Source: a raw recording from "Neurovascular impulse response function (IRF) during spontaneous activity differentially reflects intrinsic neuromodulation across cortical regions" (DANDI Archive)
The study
The authors use widefield imaging through cranial windows over both hemispheres of awake, head-fixed mice to relate spontaneous neuronal activity, haemoglobin and release of norepinephrine or acetylcholine, while tracking pupil, whisking and body movement.

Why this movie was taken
It is one of many resting-state recordings, collected to compare neuronal and vascular signals across arousal states; nobody chose it for what it shows. Female Thy1-jRGECO1a mouse, no stimulus; no drug is mentioned. Three panels show the same dorsal cortex, anterior up (possibly rotated or mirrored): left, population calcium (jRGECO1a); middle, acetylcholine (GRAB-ACh); right, total haemoglobin from reflectance (dilating vessels brighten). Grey is change from each pixel's clip median, brighter is more: calcium -4.9 to +6.7% dF/F, GRAB -3.0 to +4.3% dF/F, haemoglobin -2.2 to +2.3 uM. Single cells are not resolved. 181 frames, 0.3 s apart, 0-54 s of a longer recording; in the middle and right panels every second frame is interpolated. Fluorescence was corrected for haemoglobin absorption, but vessel artefacts can remain; motion and bleaching were not corrected. Pupil diameter was recorded separately: about 19-23% of eye diameter until 24 s, 27-31% from 24 to 36 s, then 18-25%; movement was intermittent throughout. Spatial scale unknown.

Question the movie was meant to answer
How do calcium, acetylcholine and blood volume vary over space and time during spontaneous activity, and does their relation change with arousal?

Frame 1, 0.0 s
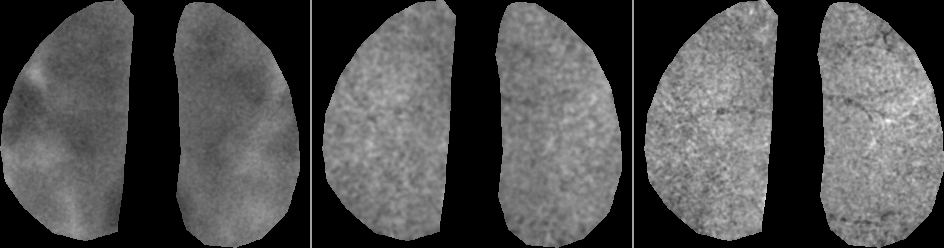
The dorsal cortex of an awake mouse is idling here with its areas out of step. In both hemispheres, jRGECO1a calcium is near or below its clip median over medial and frontal cortex and higher in lateral and posterior patches. The patches are only roughly mirrored, as expected of homotopic areas linked through the callosum. On one side, a small active lateral focus abuts a quiet patch, so neighbouring territories are in different phases.

Thy1 drives jRGECO1a mainly in excitatory pyramidal neurons, so each pixel pools spiking and dendritic and axonal calcium from many cells. GRAB-ACh reports acetylcholine, which in cortex comes largely from basal forebrain axons and typically rises with arousal and movement; in other mice these axons track both pupil diameter and whisker movement (PMC10238096). Local activity normally dilates arterioles through neurovascular coupling, raising total haemoglobin about a second later, while neuromodulators can also act on vessel tone.

Acetylcholine is now nearly even, about 0.7% above its median, without the calcium map's patchwork. Haemoglobin is about 0.3 uM above baseline, apart from thin surface vessels that are below it or, laterally in one hemisphere, further above it; slight brain movement could produce such lines. The small pupil suggests low arousal, though body movement is above its recording median. The test is whether the three signals couple differently when arousal rises.

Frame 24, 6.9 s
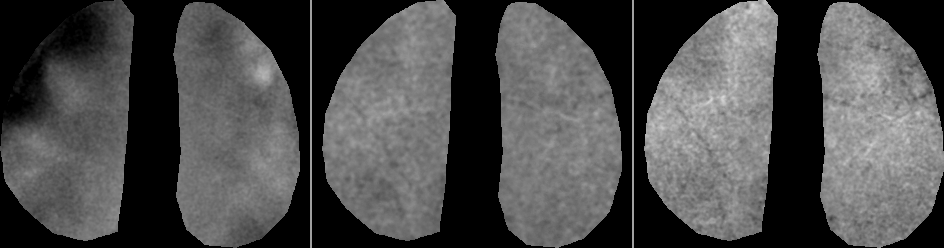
Lateral cortex, probably including somatosensory areas, swings between active and quiet within about a second. Its pyramidal populations rise in both hemispheres at 0.9-1.2 s and, more strongly, at 4.5 s, when one side has already fired 0.3 s earlier, then subside. This near-mirror recruitment suggests callosal or shared thalamic drive. By 6.9 s the symmetry breaks: anterolateral calcium falls steeply on one side, while the other keeps a small active focus. Synchronous local silence probably explains this. Recorded body movement is low then, so movement is an unlikely cause, though an edge artefact remains possible.

Acetylcholine follows a broader course. It rises frontally and medially near 2.4 s, then falls to about 1% below its median across both hemispheres at 4.2-4.8 s, even as lateral calcium surges. So strong local firing here does not require high acetylcholine. A lopsided pulse at 5.4-6.0 s climbs more than 2% above that trough as midline veins darken; it carries vessel outlines, so may be partly artefact, and has mostly decayed by 6.9 s.

Haemoglobin dips cortex-wide by about 0.9 uM near 2.4 s, most in large vessels, and recovers within 0.6 s. That suggests movement or a brief pressure change rather than local coupling. Its later rise, about 0.8 uM at 6.0 s, is too diffuse to assign to the 4.5 s burst.

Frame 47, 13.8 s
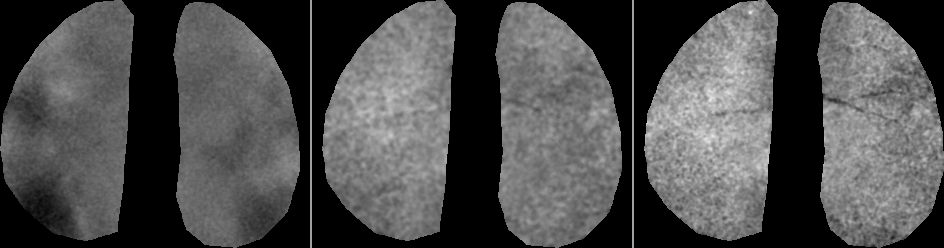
Anterolateral cortex, probably orofacial sensorimotor areas, fires in near-mirror fashion at 7.8-8.1 s, followed within about a second by the first local vascular response that fits neurovascular coupling. Haemoglobin is already rising over the same territory on both sides at 8.4 s and reaches about 1.1 and 1.5 uM at 9.0 s, lingering at 10.2 s in the stronger hemisphere, so local dilation is likely. The territory that fell silent at 6.9 s rebounds in this burst, which favours real population silence over an edge artefact.

Activity then shifts to medial and posterior patches at 9.9 s and to lateral ones at 11.4-12.6 s, while anterolateral cortex is silent at 11.4-11.7 s. Medial and posterior populations fire again at 12.9 s, before calcium quiets.

Acetylcholine is low through the 8.1 s burst, repeating the earlier dissociation, and instead rises just after each medial-posterior episode: by 10.2 s, mainly in one hemisphere, and by 13.2 s in both. Around 12.6 s branching vessels near the midline darken sharply in both the acetylcholine and haemoglobin maps as body movement increases. Brain movement or a brief emptying of surface veins probably explains this, rather than transmitter release. The 13.2 s acetylcholine pulse comes with a cortex-wide blood gain of about 0.7 uM, so release and residual absorption may both contribute.

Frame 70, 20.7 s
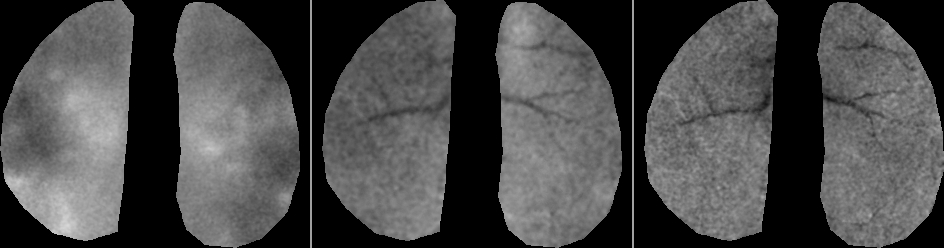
Cortex swings twice between deep quiet and strong firing, each time almost in mirror image across the hemispheres. Posterior and far-lateral populations fall into deep, bilateral silence at 16.5 s, with more than half of the exposed cortex over 2% below its median, and anterolateral populations fire on both sides 0.3 s later. Central cortex, probably limb and trunk sensorimotor areas, is near its median at 18.0 s, peaks in paired foci at 18.3 s, then falls well below its median. This silence covers one hemisphere's anterior half at 19.2 s and is bilateral by 19.5 s, while far-lateral cortex lights up on both sides. By 20.4-20.7 s medial cortex is active again and lateral cortex quiet. Synchronous withdrawal of recurrent and thalamic excitation, perhaps with inhibition, could produce such swings. No matching haemoglobin outline appears, so the silences are unlikely to be a blood-absorption artefact.

Acetylcholine rises across the central burst, from about 0.7% below its median at 18.0 s to 0.8% above at 18.6 s, on both sides, and again at 20.4 s, mainly in one hemisphere. So central firing is accompanied by acetylcholine, unlike the lateral bursts.

No clear local dilation follows the burst at 19.5 or 20.7 s, unlike after 8.1 s. Midline veins darken at 18.0 and 20.4 s in both maps, probably from brain movement or venous volume shifts; body movement is raised at the second.

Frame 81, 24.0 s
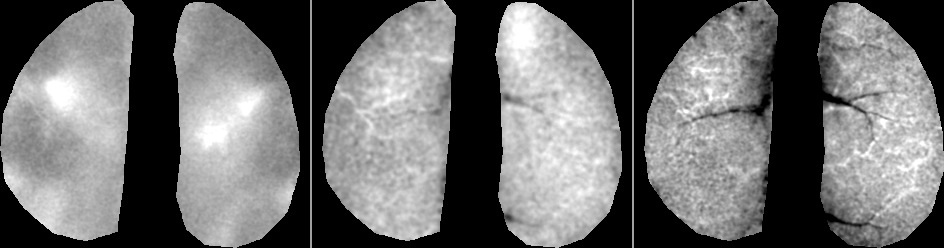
The cortex appears to cross into a more aroused state, and a strong, widespread firing burst comes with the highest acetylcholine so far. Central sensorimotor populations first fall silent in both hemispheres at 21.9 s, while acetylcholine sinks, more in one hemisphere. Frontomedial populations then fire on both sides at 22.8 s, alongside a lateral patch, and by 23.4 s the silenced central territory fires hard in near-mirror foci, still active at 24.0 s, when calcium is raised over nearly all exposed cortex.

Acetylcholine climbs frontomedially from 22.8 s and is more than 2% above its median across both hemispheres by 24.0 s, as the pupil begins to widen. Its map stays frontal-weighted while calcium peaks centrally, so it is not simply following local firing; basal forebrain release probably contributes.

At 24.0 s fine branching vessels gain haemoglobin well beyond the foci, probably arterioles dilating, while large vessels near the midline stay dark. Local coupling and arousal-driven dilation could both act. Movement could mimic part of this, and the vessel outlines in the acetylcholine map are probably residual haemoglobin artefact.

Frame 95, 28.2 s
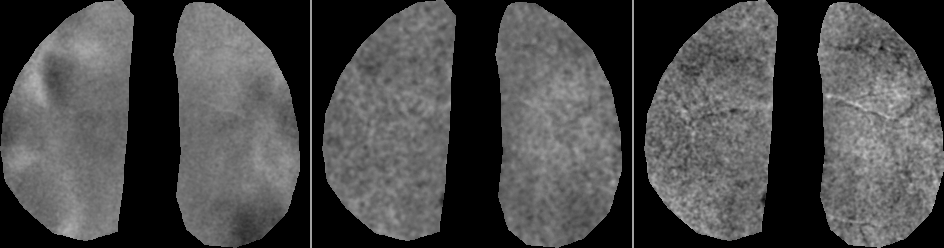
The aroused cortex fires broadly and repeatedly for about three seconds, with acetylcholine at its highest so far, before it quiets. Calcium is raised over almost the whole exposed cortex at 24.3 s, most centrally and posteriorly. After a lull at 25.2 s, central sensorimotor populations lead further bilateral bursts at 25.5, 26.1-26.4 and 27.0 s, the last two as widespread as the first, with short dips between. Firing then recedes to lateral cortex, strongest in one hemisphere, leaving small mismatched patches by 28.2 s while the pupil is still wide. Shared thalamic drive, perhaps helped by cholinergic input, could sustain such a train.

Acetylcholine pulses with this firing. It is about 2.7% above its median at 24.6 s, falls to 1.2% by 25.2 s, and peaks at 3.0% at 27.0 s, more in one hemisphere, together with the last burst. It is near its median again by 28.2 s, so release is probably phasic here rather than sustained by the wide pupil. The vessel-shaped signal at 24.6 s is partly haemoglobin artefact.

Haemoglobin rises by about 1.4 uM across both hemispheres at 24.6 s, and the midline veins go from depleted to filled within 0.6 s, too fast and global for coupling to the central foci; a pressure change or movement is likelier. At 27.0-27.6 s blood volume is higher over the central territories than elsewhere, which does fit local dilation.

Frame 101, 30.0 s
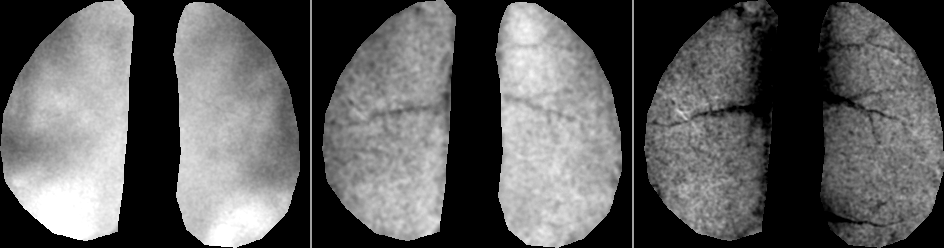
The aroused cortex passes from quiet back to broad activity within 0.6 s. Frontal populations fire on both sides at 28.8 s, and lateral ones at 29.4 s. One hemisphere's lateral cortex then fires strongly at 29.7 s. By 30.0 s calcium is raised almost everywhere, peaking in near-mirror posterior territories, probably visual areas. Body movement averages above its recording median in these seconds while whisking is near its own, so a modest movement bout with an arousal burst could explain this, though its exact timing is not resolved.

Acetylcholine sinks across both hemispheres until 29.4 s, then is about 1.8% above its median by 30.0 s, more in one hemisphere. That repeats the dip and rise before 24 s and supports phasic release; interpolation prevents judging whether acetylcholine or calcium leads.

Haemoglobin falls sharply along the midline and in large veins, probably from venous emptying or brain movement. Tissue between them shows no dilation yet. The posterior calcium foci lack a matching haemoglobin pattern, but residual artefact could add to the global rise.

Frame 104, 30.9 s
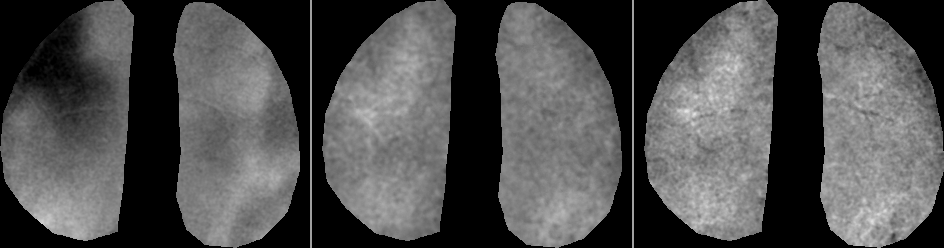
The broad activation collapses within 0.6 s, and one hemisphere's anterolateral and central cortex then falls silent while the pupil is still wide. Posterior firing shrinks from 30.3 s, and most populations are near their median by 30.6 s. The silence appears by 30.9 s, sparing the frontomedial edge. The opposite hemisphere stays near or slightly above its median there, so this resembles the lopsided silence at 6.9 s. Loss of recurrent or thalamic drive, perhaps with inhibition, is probable.

Acetylcholine subsides in the hemisphere where it was highest, again suggesting phasic release. In the other, a fronto-central band is raised from 30.6 s, but haemoglobin rises in much the same place, so residual absorption artefact may contribute. That haemoglobin rise precedes the silence and does not share its outline, making blood absorption an unlikely cause of it.

The fronto-central blood gain, and a weaker posterior one in the opposite hemisphere, could be delayed local dilation after firing. The midline veins refill by 30.6 s, too fast for coupling, which favours pressure or movement.

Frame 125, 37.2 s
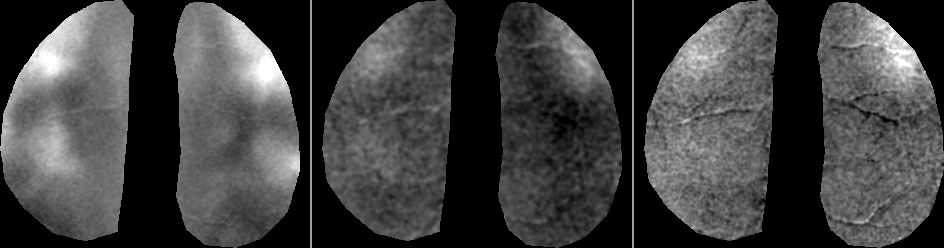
The aroused cortex produces one more broad acetylcholine and blood-volume pulse, then, as the mouse becomes still, its anterolateral populations, probably orofacial sensorimotor, fire in repeated near-mirror bursts with blood volume following. The silence I called lopsided becomes bilateral by 31.5 s, so one hemisphere led; it has lifted by 33.0 s. Calcium is mildly raised over most cortex at 33.3-33.6 s, when acetylcholine reaches about 2% above its median and haemoglobin about 1.2 uM, on both sides. Release, dilation and residual absorption cannot be separated in such a shared rise. Posterior cortex is quiet on both sides at 34.2 s.

Body movement falls below its recording median from 34 s. Paired anterolateral foci fire at 34.8-35.1, 36.0-36.3 and 36.9-37.2 s, with lulls at 35.4 and 36.6 s when lateral patches are active instead.

Haemoglobin starts rising over the anterolateral foci by 36.0 s and reaches about 0.9 and 1.5 uM at 37.2 s, which fits local dilation; the stillness makes movement an unlikely cause. Coupling also fits 31.8 s: blood is lower over silenced anterolateral cortex, and higher posteriorly about two seconds after the 30.0 s burst.

Acetylcholine is below its median across most cortex from 34.8 s, before the pupil narrows at 36 s. Its anterolateral patches overlap firing and blood, so local release and residual artefact are both possible.

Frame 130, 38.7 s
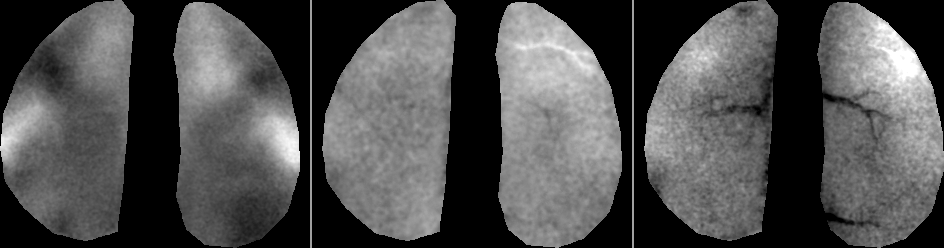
Firing passes from anterolateral to lateral cortex, while blood volume stays high over the territory that was active earlier. The anterolateral foci fade at 37.5 s as lateral populations fire on both sides, then return at 37.8 s, weaker in one hemisphere. At 38.1 s one hemisphere fires centrally alone. By 38.4 s a frontomedial-to-lateral band is active in both, and at 38.7 s it has shrunk to paired lateral foci beside newly silent anterolateral cortex. Shared thalamic or callosal drive probably keeps the hemispheres aligned.

Haemoglobin remains raised over the silenced anterolateral cortex, about 1 and 2 uM, as expected if dilation outlasts the firing that evoked it. A smaller lateral gain, near 0.4 uM by 38.4 s, begins about a second after the lateral firing at 37.5 s and also fits coupling. The midline and posterior veins darken by 38.7 s, probably from movement or venous emptying, as body movement resumes after about four still seconds.

Acetylcholine climbs from low to slightly above its median across both hemispheres, although the pupil is small again, so another phasic release, perhaps linked to movement, is likely. Its anterolateral patches dissolve while blood stays high, which weakens residual absorption as their sole cause.

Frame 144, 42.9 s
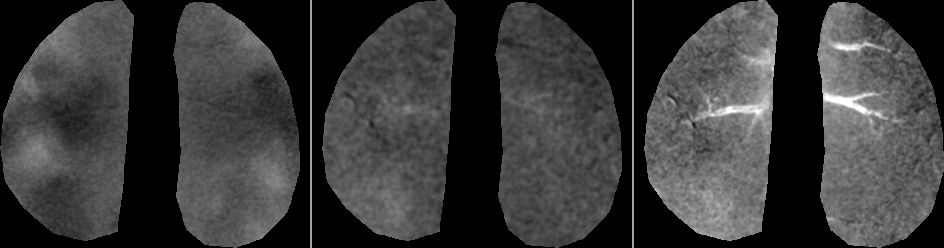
Acetylcholine stays high for over a second while posterior cortex fires broadly and the mouse moves, although the pupil is small. Lateral populations fall silent on both sides by 39.3 s as posterolateral ones fire, and by 39.6-40.2 s strong posterior firing, saturating part of the map, joins raised calcium over most of the cortex. Acetylcholine holds at about 2% above its median from 39.0 to 40.2 s, most frontomedially in one hemisphere, rises again to 1.6% at 41.4 s, and is well below its median on both sides by 42.9 s. Body movement is at its highest of the clip from 38 to 42 s, so movement-linked basal forebrain activity can probably act without a wide pupil.

One hemisphere's anterolateral cortex goes silent alone at 40.8 s, like the lopsided silences before, then near-mirror central foci fire at 41.4 s. Firing is weak and patchy by 42.9 s.

Haemoglobin reaches about 1.4 uM laterally at 39.6 s, continuing the delayed dilation after lateral firing. The anterolateral gain has gone by 40.8 s. Posterior cortex gains blood on both sides at 40.8 s, about a second after its burst, and keeps it in one hemisphere at 41.4 s, which fits coupling. Midline-draining veins darken at 41.4 s, then turn bright by 42.0 s and stay so as movement stops. Brain displacement or venous pressure is likelier than coupling.

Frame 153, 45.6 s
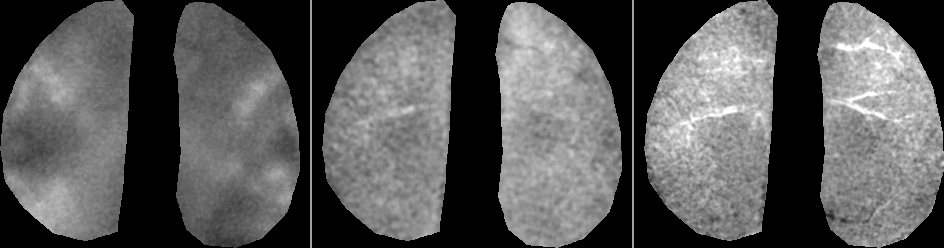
Lateral cortex, probably somatosensory, goes from deep silence to one of this recording's strongest bursts within 0.3 s, and a broad medial wave follows, while the pupil is small, so wide-pupil arousal is not required. Far-lateral and anterolateral edges fire on both sides at 43.8 s, then far-lateral cortex quiets by 44.4 s. At 44.7 s one hemisphere's lateral cortex is profoundly silent while its counterpart keeps a small active focus. At 45.0 s both fire, hardest in the hemisphere just silenced, sparing medial cortex. By 45.3 s firing has moved into medial, central and posterior cortex on both sides, raising calcium over most of the field. By 45.6 s lateral territories are silent again and paired anterolateral strips are active. Shared thalamic or callosal drive after a down-like state could produce this; body movement is raised in these seconds, so a movement-related input is possible.

Acetylcholine is low from 43.2 s, still low at the lateral burst, then high across both hemispheres by 45.6 s, more in one. Its rise therefore follows or accompanies the medial wave more closely than the lateral burst, which fits phasic release.

Haemoglobin rises diffusely from 44.4 s, before the burst, so that start cannot be a response to it; frontal and lateral gains at 45.6 s may partly follow the 43.8 s firing.

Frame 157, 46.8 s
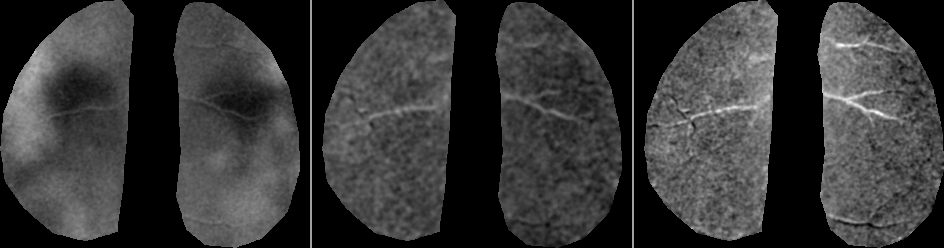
Central sensorimotor populations pass from firing to deep, near-mirror silence within a second, while the acetylcholine pulse dies away. Activity moves from the anterolateral strips into paired central territories at 45.9 s, then fades to near its median by 46.2 s. Far-lateral cortex is quiet on both sides at 46.5 s. By 46.8 s it has rebounded in one hemisphere, with only an anterolateral edge active in the other, as the central silence appears. Withdrawal of shared thalamic or recurrent drive probably explains the silence; haemoglobin has no matching outline.

Acetylcholine falls steadily after 45.6 s and is below its median on both sides by 46.8 s, lowest where it had been highest. This looks like brief release followed by clearance, though sensor kinetics also shape the decay.

Tissue haemoglobin stays raised frontally and laterally until 46.2 s, then subsides, consistent with waning dilation. Surface vessels have stayed bright since 42.0 s and show in all three maps, some with paired bright and dark edges. Body movement is now low, so a lasting shift in brain position or sustained venous filling explains them better than ongoing movement.

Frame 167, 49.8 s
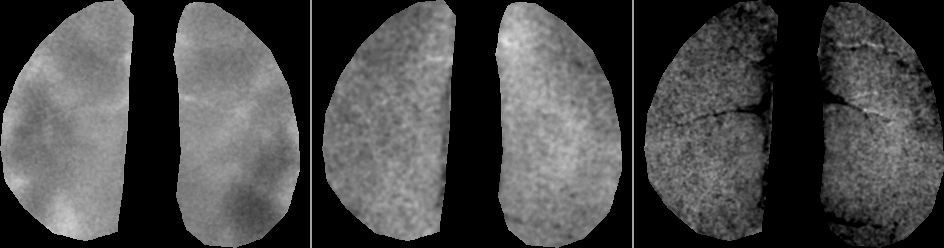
Acetylcholine begins another pulse as firing changes from rapidly shifting patches into broad activation, with the pupil still small but body movement and whisking high. Posterolateral populations fire on both sides at 47.4 s, then paired medial and anterolateral ones at 47.7 s beside silent far-lateral cortex. Activity spreads medially and centrally by 48.9 s, then settles into a nearly even, mildly raised level, with one hemisphere's posterolateral cortex quiet at 49.8 s.

Acetylcholine is very low until 48.6 s, climbs across the medial firing and is about 0.8% above its median by 49.8 s, a swing of some 2.5%, more in one hemisphere. It keeps rising as haemoglobin goes from high to low, so residual absorption alone is an unlikely cause.

Tissue haemoglobin rises diffusely by 48.3 s, then most over one hemisphere's central-lateral cortex at 48.6-49.2 s, which fits coupling to firing there at 47.1-48.3 s. The midline veins then darken abruptly, probably by emptying or brain movement. Acetylcholine rises also met darkening midline veins near 5.4, 20.4, 24.0, 26.4, 30.0, 39.0 and 41.4 s, so movement bouts may drive both. In other mice, cholinergic axons across dorsal cortex activate together with whisker movements (PMC10238096).

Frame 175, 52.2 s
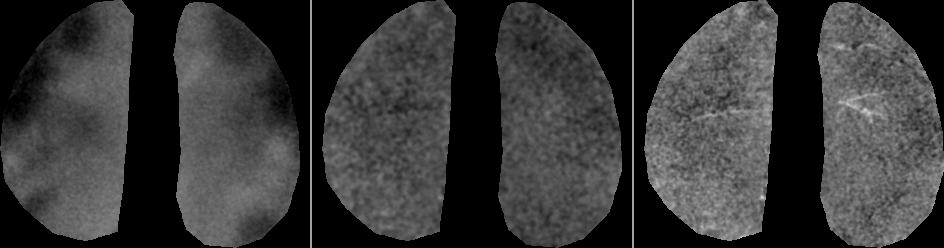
The broad activation breaks up through one last central burst into deep lateral and frontal silence, while the acetylcholine pulse ends in two steps. Central sensorimotor populations fire on both sides at 50.7 s, about twice as strongly in one hemisphere, and subside by 51.0 s. Silence then takes one hemisphere's anterolateral and central cortex at 51.6 s; at 51.9 s its far-lateral cortex is still silent while the other side fires posterolaterally. At 52.2 s silence occupies anterolateral and frontal cortex almost in mirror image, so one hemisphere again seems to lead. Withdrawal of shared thalamic or recurrent drive is probable; haemoglobin has no matching outline.

Acetylcholine falls below its median by 50.4 s, rebounds to about 0.5% above it at 51.0 s, just after the central burst, and is below its median on both sides again by 52.2 s. Its first fall runs against rising haemoglobin, so residual absorption alone cannot explain it; the rebound runs with it, so artefact may add there. Brief release and clearance fit the sequence.

Midline veins refill within a second and haemoglobin peaks diffusely at 51.0 s, again suggesting venous pressure or movement. No clear focal dilation follows the central burst by 52.2 s.

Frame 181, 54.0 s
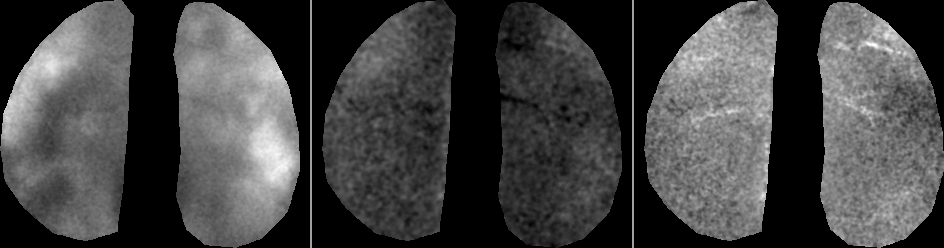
Lateral cortex ends the clip swinging between firing and silence in alternating territories, with acetylcholine low, the pupil small and the mouse still. Anterolateral populations fire on both sides at 52.5 s while the cortex just behind is silent. Far-lateral foci follow at 52.8 s and are silent by 53.1 s. Anterolateral firing returns, stronger, at 53.4 s, then far-lateral cortex fires hard at 53.7 s as anterolateral cortex quiets, more deeply in one hemisphere. Shared thalamocortical slow rhythms are a plausible cause, though sampling every 0.3 s could disguise faster ones. Symmetry weakens at 54.0 s.

Acetylcholine sinks further, lowest frontomedially, so these strong bursts again need no high release. Surface vessels turn dark there while bright in haemoglobin, which points to residual absorption.

Haemoglobin rises anterolaterally by 53.4-54.0 s, about a second after the first burst and more in one hemisphere, and stays below its median over lateral cortex on both sides through its silences; both fit local coupling, and low body movement makes displacement an unlikely cause. With only one wide-pupil episode, the clip cannot establish that this coupling changes with arousal.

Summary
Pyramidal populations in this awake cortex alternate between near-mirror bursts and silences, probably through shared thalamic and callosal drive, while acetylcholine and blood volume follow broader courses. Lateral and anterolateral cortex fires in bursts at 4.5 and 7.8-8.1 s with acetylcholine low; central cortex fires at 18.3 s and acetylcholine rises with it. As the pupil widens, broad, centrally weighted bursts at 23.4-24.6 and 25.5-27.3 s come with the clip's highest acetylcholine, 3.0% above median at 27.0 s. Further broad activation at 30.0 s collapses by 30.9 s, and a shared acetylcholine and blood pulse follows at 33.6 s. When the mouse becomes still, anterolateral populations fire repeatedly at 34.8-37.8 s, with blood volume rising over them and acetylcholine low. With the pupil small but body movement high, acetylcholine pulses again at 39.0-40.2, 45.6 and 49.8 s, each with or just after medial, central or posterior firing. At 54.0 s lateral firing is strong, acetylcholine low and the mouse still. These pulses suggest phasic basal forebrain release; fast, cortex-wide vessel changes suggest movement or venous pressure.

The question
Partly. Calcium varies within a second in local, largely bilateral territories; acetylcholine varies more broadly, often frontomedially weighted. Averaged over cortex they rise and fall together (correlation about 0.7, acetylcholine up to 0.3 s later), but the link is regional: it is strong with medial, central and posterior firing (0.78), weaker with lateral and anterolateral firing (0.44), and the lateral part disappears once medial firing and blood volume are allowed for. The same pattern holds in four other recordings of the set, from this and one other mouse. Tissue blood volume follows local firing by about 0.9-1.2 s over most cortex once the shared signal is removed. With the wide pupil all three signals are higher on average, and calcium and acetylcholine correlate at 0.89, against 0.2-0.6 in 12 s windows before and 0.65-0.8 after, when the mouse moved with a small pupil. So tighter coupling accompanies arousal here but is not exclusive to a wide pupil, and one episode cannot prove it. Residual absorption, optical crosstalk and movement could inflate shared signals.

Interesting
First, acetylcholine seems tied to one kind of activity. All 14 clear pulses had medial, central or posterior firing within the preceding 0.9 s, whereas lateral and anterolateral bursts at 4.5, 8.1, 37.2 and 53.7 s had low acetylcholine. Broad medial firing may share a basal forebrain or movement drive that lateral bursts lack. Confidence is moderate for the association, low for the cause. Silencing basal forebrain cholinergic neurons, with a ligand-insensitive GRAB control, would test it.

Second, the eleven largest sudden drops in midline-vein blood were each followed within 1.2 s by an acetylcholine rise, averaging 1.9% against about 0.6% at shifted times, and vein swings were larger in seconds with more recorded movement. Movement bouts may both recruit cholinergic neurons, whose axons track whisking in other mice (PMC10238096), and shift venous blood or the brain. Veins also stayed bright from 42.0 s. Confidence in the coincidence is moderate to high. Aligning events to the full-rate accelerometer, with motion correction, would separate these.

Third, one hemisphere's anterolateral cortex repeatedly falls silent first or deeper, at 6.9, 15.6, 30.9, 40.8 and 51.6 s, always the same side. Local down-like states could spread through the callosum, which helps synchronise ongoing bilateral activity (PMC6510533); uneven sensor expression or window quality could also cause it. Confidence is low, because the two sides are otherwise synchronous at this sampling. Faster imaging with bilateral electrodes, then callosal silencing, would test it.

